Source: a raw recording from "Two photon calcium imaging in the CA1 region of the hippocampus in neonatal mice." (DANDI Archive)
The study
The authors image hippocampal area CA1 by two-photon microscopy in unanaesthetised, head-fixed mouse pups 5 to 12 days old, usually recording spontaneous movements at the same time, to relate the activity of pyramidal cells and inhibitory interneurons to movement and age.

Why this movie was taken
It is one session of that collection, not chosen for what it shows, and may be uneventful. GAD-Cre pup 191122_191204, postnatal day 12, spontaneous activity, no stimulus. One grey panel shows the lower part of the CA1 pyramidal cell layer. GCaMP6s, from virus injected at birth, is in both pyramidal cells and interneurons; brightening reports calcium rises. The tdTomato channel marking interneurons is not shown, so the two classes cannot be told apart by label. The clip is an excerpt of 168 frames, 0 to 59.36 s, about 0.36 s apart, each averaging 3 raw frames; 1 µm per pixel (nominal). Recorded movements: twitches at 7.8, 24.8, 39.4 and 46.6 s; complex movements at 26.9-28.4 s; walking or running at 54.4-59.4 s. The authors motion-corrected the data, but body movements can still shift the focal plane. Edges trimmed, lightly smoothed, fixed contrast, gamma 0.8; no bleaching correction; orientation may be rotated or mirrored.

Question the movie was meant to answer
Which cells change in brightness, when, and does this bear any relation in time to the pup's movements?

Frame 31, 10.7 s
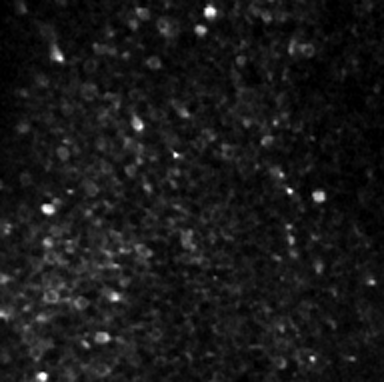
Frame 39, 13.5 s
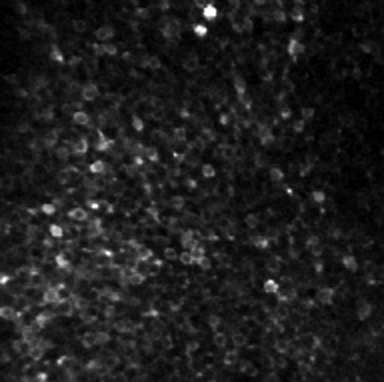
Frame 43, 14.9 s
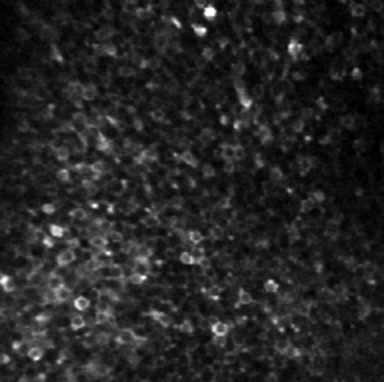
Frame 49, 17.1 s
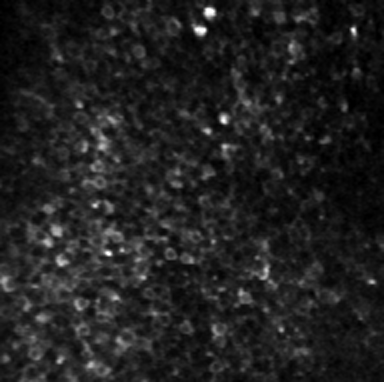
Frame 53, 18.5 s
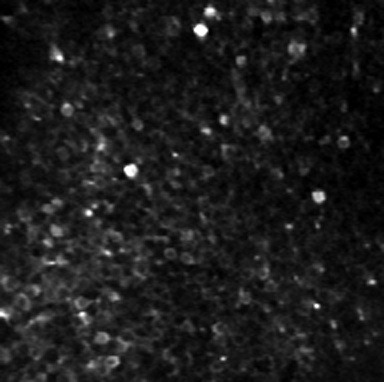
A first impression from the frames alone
A recurring set of cells takes over as each broad recruitment ends. Frames: of 18 somata that rose both after the first twitch and at 17.4 s, 11-16 rose again after each later twitch and at the run, against about one in ten of the rest. This includes a handover with no movement (17-18 s). Inference: a stable group active out of phase with the pyramidal recruitment would fit interneurons that help end it, cells rebounding when it ends, or a separate pyramidal assembly. The cells brighten as the rings fade, which leaves it open whether they cause or follow the decline.

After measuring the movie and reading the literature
Same cells light up as each burst fades
In a one-minute recording from the hippocampus of a 12-day-old mouse pup, about 25 of the same scattered cells tend to switch on each time a wave of activity in the main cell population fades, usually just after a twitch but once with no recorded movement; their type and their role are untested.

Two tests that would decide the biology could not be run: identifying the cells by tdTomato, and silencing them. Cell type and any role in ending the bursts are therefore inference.

What is seen is a recurring set of cells. Most CA1 cells in this P12 pup brighten together in slow episodes, and as each fades a small scattered set lights up. Of 366 ROIs, 25 responded to at least three of four twitches. At the handover near 17 s, not used for selection and with no recorded movement, 20/25 started a transient against 9% of the rest; at the run 19/25 against 8%. The enrichment at 17 s was 0.71, against at most 0.25 at 58 other frames away from movements. Stricter and cruder detectors give weaker recurrence, 6/13 and 15-22 of 33. The rises are in raw fluorescence without a change in background texture, except during the run. Three-frame averaging blurs timing to 0.36 s but cannot choose which cells recur.

Other P12 movies agree only in part. Held-out enrichment appears in a second field of the same pup and in a wild-type pup, with 28-34% of the group responding at the positive events, but fails at 36.8 s and at a twitch in the former. A third P12 movie, with only seven selected cells, shows none at its movement-free peak. The P7 movie shows no recurrence, but its frequent movements prevent a clean test.

Timing limits the inference. After twitches the group starts at 0.4-0.7 s, within a frame or two of the population's fall. Near 17 s population onsets had already dropped from 12 to 1-3 per frame when the group began, so there is no sign that it started that decline. This late start is not a rule: across six movement-free peaks in three movies the lag was 1.1-2.8 s in four and zero in two. Pure rebound is unlikely because the group rises strongly after weak episodes, though seven events cannot exclude a contribution.

The likeliest reading is a mostly GABAergic set driven by movement or arousal. The source paper, PMC9363116, reports that polarity for interneurons and pyramidal cells at P10-12, and a one-sided correlation at rest at P9-12. Resting brightness and size agree; nuclear outline does not separate the group.

The core is thus published from these recordings. What may be left is that the same cells serve movement-linked and some movement-free endings. That rests on one clear event here and weaker ones elsewhere, and a small unscored movement remains possible: image jitter was ordinary at 17 s, but it clearly flags only two of four twitches. The tdTomato channel, the behaviour video and the rest of the roughly 25-minute session would settle it.

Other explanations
1. The group ends each burst (about 25% at movement-linked ends, 10% at the 17 s end). For: at twitches the group's half-rise falls within about 0-2 frames of the population's half-fall. Against: at 17 s population onsets were already 1-3 per frame. A small earlier volley would be invisible at 0.36 s with GCaMP6s; no perturbation was done.
2. Rebound (10% as main cause). Against: large rises after weak bursts and in 709. For: the 7-event size correlation is positive though not significant (rho=0.41).
3. A second pyramidal assembly (15-20%, possibly mixed in). For: ring-shaped members, no difference in centre/ring index. Against: polarity by cell class in the source.
4. An unscored movement at 17 s (35%). For: onset as sharp as after a twitch; the source says undetected movements such as whisking cannot be excluded. Against: jitter is ordinary (0.23; 95th percentile 0.35). But jitter near the event exceeds that level for only 2 of 4 twitches, so this is weak evidence.
5. Focal shift, subtraction, averaging or very active cells by chance (below 5% before the run): checks.

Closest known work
Nearest: PMC9363116 (opened, passages). Same: this dataset and age, interneurons up and pyramidal cells down after movement, and a one-sided correlation at rest. Left as new: recurrence of the same individual cells (20/25 at one movement-free end) and the order of that one event.
PMC11501041 (opened, passages): adult CA1 interneurons are more mutually correlated than pyramidal cells, but both classes rise in locomotion, so polarity differs.
PMC10810866 (abstract opening only): development of inhibition and ripples at P4-12, electrophysiology.
PMC12411278 (abstract opening only): adult CA1, odour-triggered inhibition by stable numbers of interneurons with cell turnover across days.

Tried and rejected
Focal shift: background texture negative before the run. Over-subtraction: raw signal used. Chance: circular-shift null and whole-movie time comparison. A general late start at rest: came out mixed, 4 of 6, so dropped as a rule. Absence at P7: not testable cleanly, so dropped. Burst size: no significant relation but only 7 events. Centre/ring index as class marker: uninformative. Jitter as a movement detector: too insensitive. Fixed-rise detector: weaker recurrence, 15-22 of 33.

